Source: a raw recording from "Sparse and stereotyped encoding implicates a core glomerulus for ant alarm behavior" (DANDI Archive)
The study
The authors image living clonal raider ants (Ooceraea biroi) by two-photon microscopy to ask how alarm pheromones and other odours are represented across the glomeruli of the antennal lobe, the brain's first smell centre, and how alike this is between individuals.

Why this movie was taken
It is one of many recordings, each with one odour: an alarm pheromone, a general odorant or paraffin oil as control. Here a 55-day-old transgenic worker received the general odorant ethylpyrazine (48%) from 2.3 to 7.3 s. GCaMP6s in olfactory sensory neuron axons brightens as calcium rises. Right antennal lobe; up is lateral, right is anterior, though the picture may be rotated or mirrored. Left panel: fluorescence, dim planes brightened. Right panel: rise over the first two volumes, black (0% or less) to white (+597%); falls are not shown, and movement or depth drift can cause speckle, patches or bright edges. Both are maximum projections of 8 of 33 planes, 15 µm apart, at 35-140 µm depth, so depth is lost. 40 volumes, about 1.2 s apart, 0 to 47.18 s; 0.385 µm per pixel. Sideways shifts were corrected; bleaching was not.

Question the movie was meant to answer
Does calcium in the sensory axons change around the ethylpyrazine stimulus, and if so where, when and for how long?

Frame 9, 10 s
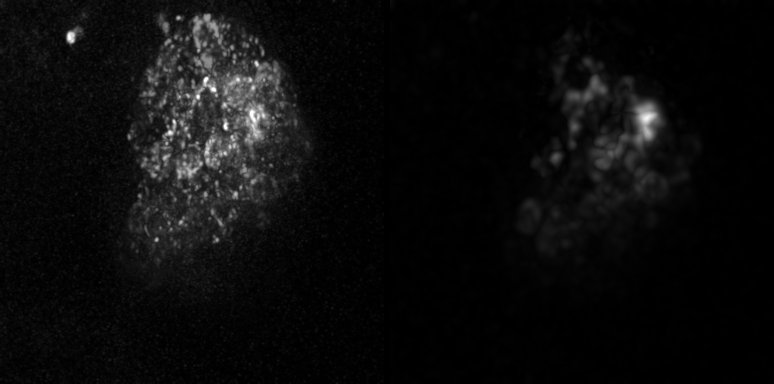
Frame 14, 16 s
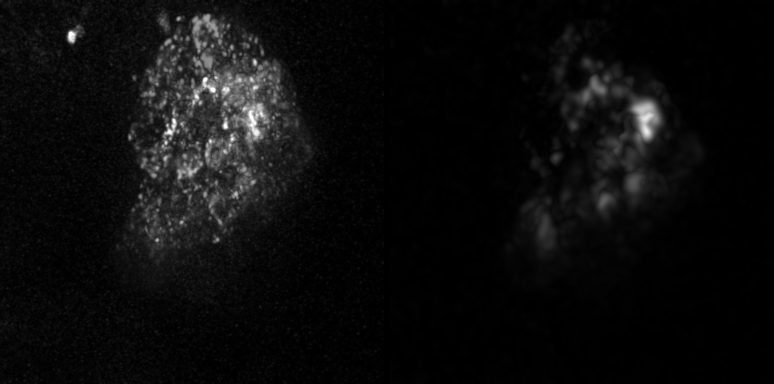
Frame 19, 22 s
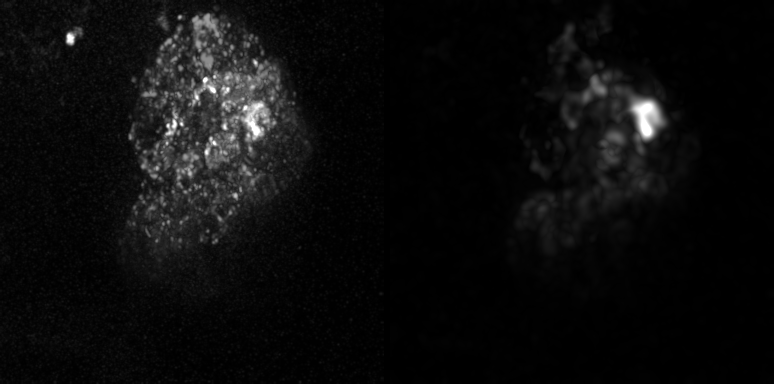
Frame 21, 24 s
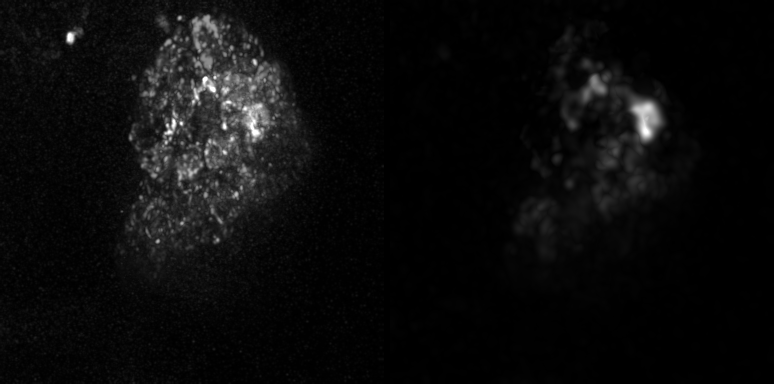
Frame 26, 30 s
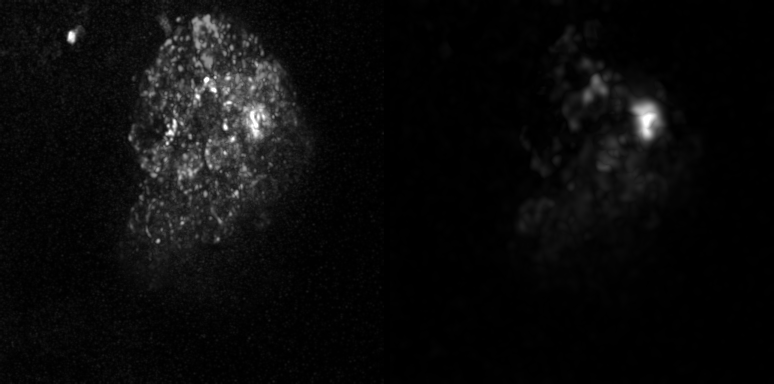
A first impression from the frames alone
One sensory input site keeps high calcium for almost 40 s after a 5 s odour pulse, while neighbouring inputs drain away. In the frames the focus is still the brightest site at 47 s, whereas the middle and medial lobe have faded strongly. The notes put it near 200% above rest at the end and report the same in a second trial but not with paraffin oil. GCaMP6s decay usually takes seconds, so sensor kinetics alone should not do this. Because all glomeruli share one sensor and one odour history, the contrast between sites points to something specific to this receptor class: very high affinity, so that traces of ethylpyrazine still drive it; persistent firing; or slow calcium clearance. A lasting single-glomerulus signal could act as a short memory of recent exposure, but that is a guess.

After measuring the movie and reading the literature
One ant smell site outlasts its odour
After a five-second puff of ethylpyrazine, a glomerulus at the front of the ant's smell centre stays bright for the remaining 40 seconds while most other responding sites fade further, in four of four recordings from three ants, for a reason that these recordings cannot settle.

The cause of this tail cannot be tested in these recordings: there is no measure of odour at the antenna, no dilution, no purge and no spike recording. What can be tested is whether the tail is real.

It is. In the main movie one anterior glomerulus rises with ethylpyrazine, keeps climbing after the valve nominally closes at 7.3 s, peaks near 528% at about 22 s and averages 82% of that in the last five volumes. The reader's 200% is too low. In all four ethylpyrazine movies, from three ants, an anterior glomerulus is the brightest late site. Tracked to allow for movement, it ends at 0.68-0.82 of peak, against medians of 0.12-0.46 for other responding cells.

It is not the only persistent site. Cells holding as large a fraction as the focus number 1 of 62, 0 of 28, 18 of 229 and 1 of 31. Only the same-ant repeat shows a single site left alone. In the main movie the rest roughly halve rather than drain away.

The projection, excerpting and display shape the curve but do not create the tail. Raw fluorescence stays at about 185 of a maximum near 190 grey levels. Only 8 of 33 planes were used, and wobble changes the glomerulus's outline; the brightest patch moves 34 pixels in one ant. One ant's continuing climb may therefore be partly drift, and clipping flattens the middle of the traces.

Paraffin oil gives no such signal in one movie. In one movie with 4-methyl-3-hexanol, in another ant, a 305% anterior glomerulus falls to 0.16 even when tracked, so the sensor can report a decline. In one ant, equally large ethylpyrazine responses fall below 0.2, so size alone is not the reason.

The likeliest cause is continued drive. Other sites also peak 4-12 s after offset, so odour probably lingers and a sensitive receptor may read traces. Alternatively the receptor switches off slowly, as shown in flies, where half-second pulses of certain odours cause minutes of firing and pyrazine ligands are cited. Saturation is not excluded in this ant. Slow calcium clearance is not excluded either: the repeat's raw baseline looked higher, though contrast and position differ.

The source paper was not readable. The follow-up from the same group follows six other glomeruli and does not mention this tail in the passages read. What is left as new is an ant case of a known kind; the same glomerulus across ants is inferred from position and shape.

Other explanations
1. Sensor saturation hiding a decline (about 10% as sole cause; may contribute). For: flat top in main and the repeat. Against: over 1000% dF/F in one ant argues for headroom there; equally strong cells decay in ant 15991011. Calcium would still have to be high at 47 s. Not excluded in this ant.
2. Slow calcium clearance in these axons (about 7%). Against: signal keeps rising after offset. No movie runs long enough to see recovery. dF/F is normalised to each trial's own start, so a low start in the repeat is not evidence of clearance; raw baseline was in fact higher relative to lobe in the repeat (92/55.5 v 66.6/52), which could be residual calcium, but position and contrast differ and trial order is unknown.
3. Depth drift making or shaping the plateau (about 3% for persistence; likely contributes to shape). For: planes 15 µm apart; the brightest patch moves 34 pixels in ant 15991011 and 9 in ant 16004310, so the latter's late climb and the former's fixed-point 0.59 are unreliable. Against: persistence survives tracking in 4 of 4, and lobe-minus-focus correlation to the start ends at 0.91-0.95.
4. Solvent or air flow (<2%): paraffin flat at the site, though the registration error was 0.35; speckle in a broad anterior box reaches 89% but no 400% plateau. One control only.
5. Different glomeruli across ants: matched by anterior edge position and ring shape, not atlas; same identity is inferred.

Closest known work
Nearest opened: PMC4735300 (passages), Boyle et al. 2016. In Drosophila Or42b neurons a 0.5 s pulse of some odorants causes tonic firing for minutes while equally strong ligands end in 2-6 s; receptor-specific, masks later odours. Same: brief pulse, odour- and receptor-dependent persistence. Differs: fly, spikes, other odorants, receptor cause demonstrated. It cites Montague et al. 2011 ('some supersustained') for a class of pyrazine ligands, the closest in odorant class; Montague (PMC3116233) was tried and not available, so known only by that citation. Left as new: the ant, an identified-by-position anterior glomerulus, ethylpyrazine, axonal calcium. The mechanism is not new.
PMC5960692 (passages), Ludke et al. 2018: fly receptor-neuron axon calcium is on, off or prolonged after 10 s odours; most glomeruli reach baseline within 20 s, odour pulse checked with PID. Same readout, shorter.
PMC4994068 (passages): strong odour pulses give sustained OSN activity, sharpened presynaptically by GABA; ordinary intensity effect over seconds.
PMC11265976 (passages): same ant line and sensor; slower decline of 3-hexanone responses in PGb of old ants. Different odour and glomerulus.
PMC12582328, PMC9028461: not opened.

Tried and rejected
Tail made by the dF/F display: rejected, the raw panel shows it. Tail simply scales with peak: rejected, rank correlation of early peak with late fraction among other cells is -0.28, -0.15, -0.27, -0.07. GCaMP6s kinetics alone: rejected by one 4-methyl-3-hexanol movie; drift there remains possible in part, since lobe correlation to the start falls to 0.83 and the brightest patch moves. Solvent: rejected on one movie. Sole persistence: rejected as worded, true in 1 of 4 movies. My earlier argument that a repeat starting near baseline excludes slow clearance: withdrawn, since each trial is normalised to its own start. The late area-above-half measure in the 4-methyl-3-hexanol movie is meaningless because no focus remains. Memory role: no test possible here.

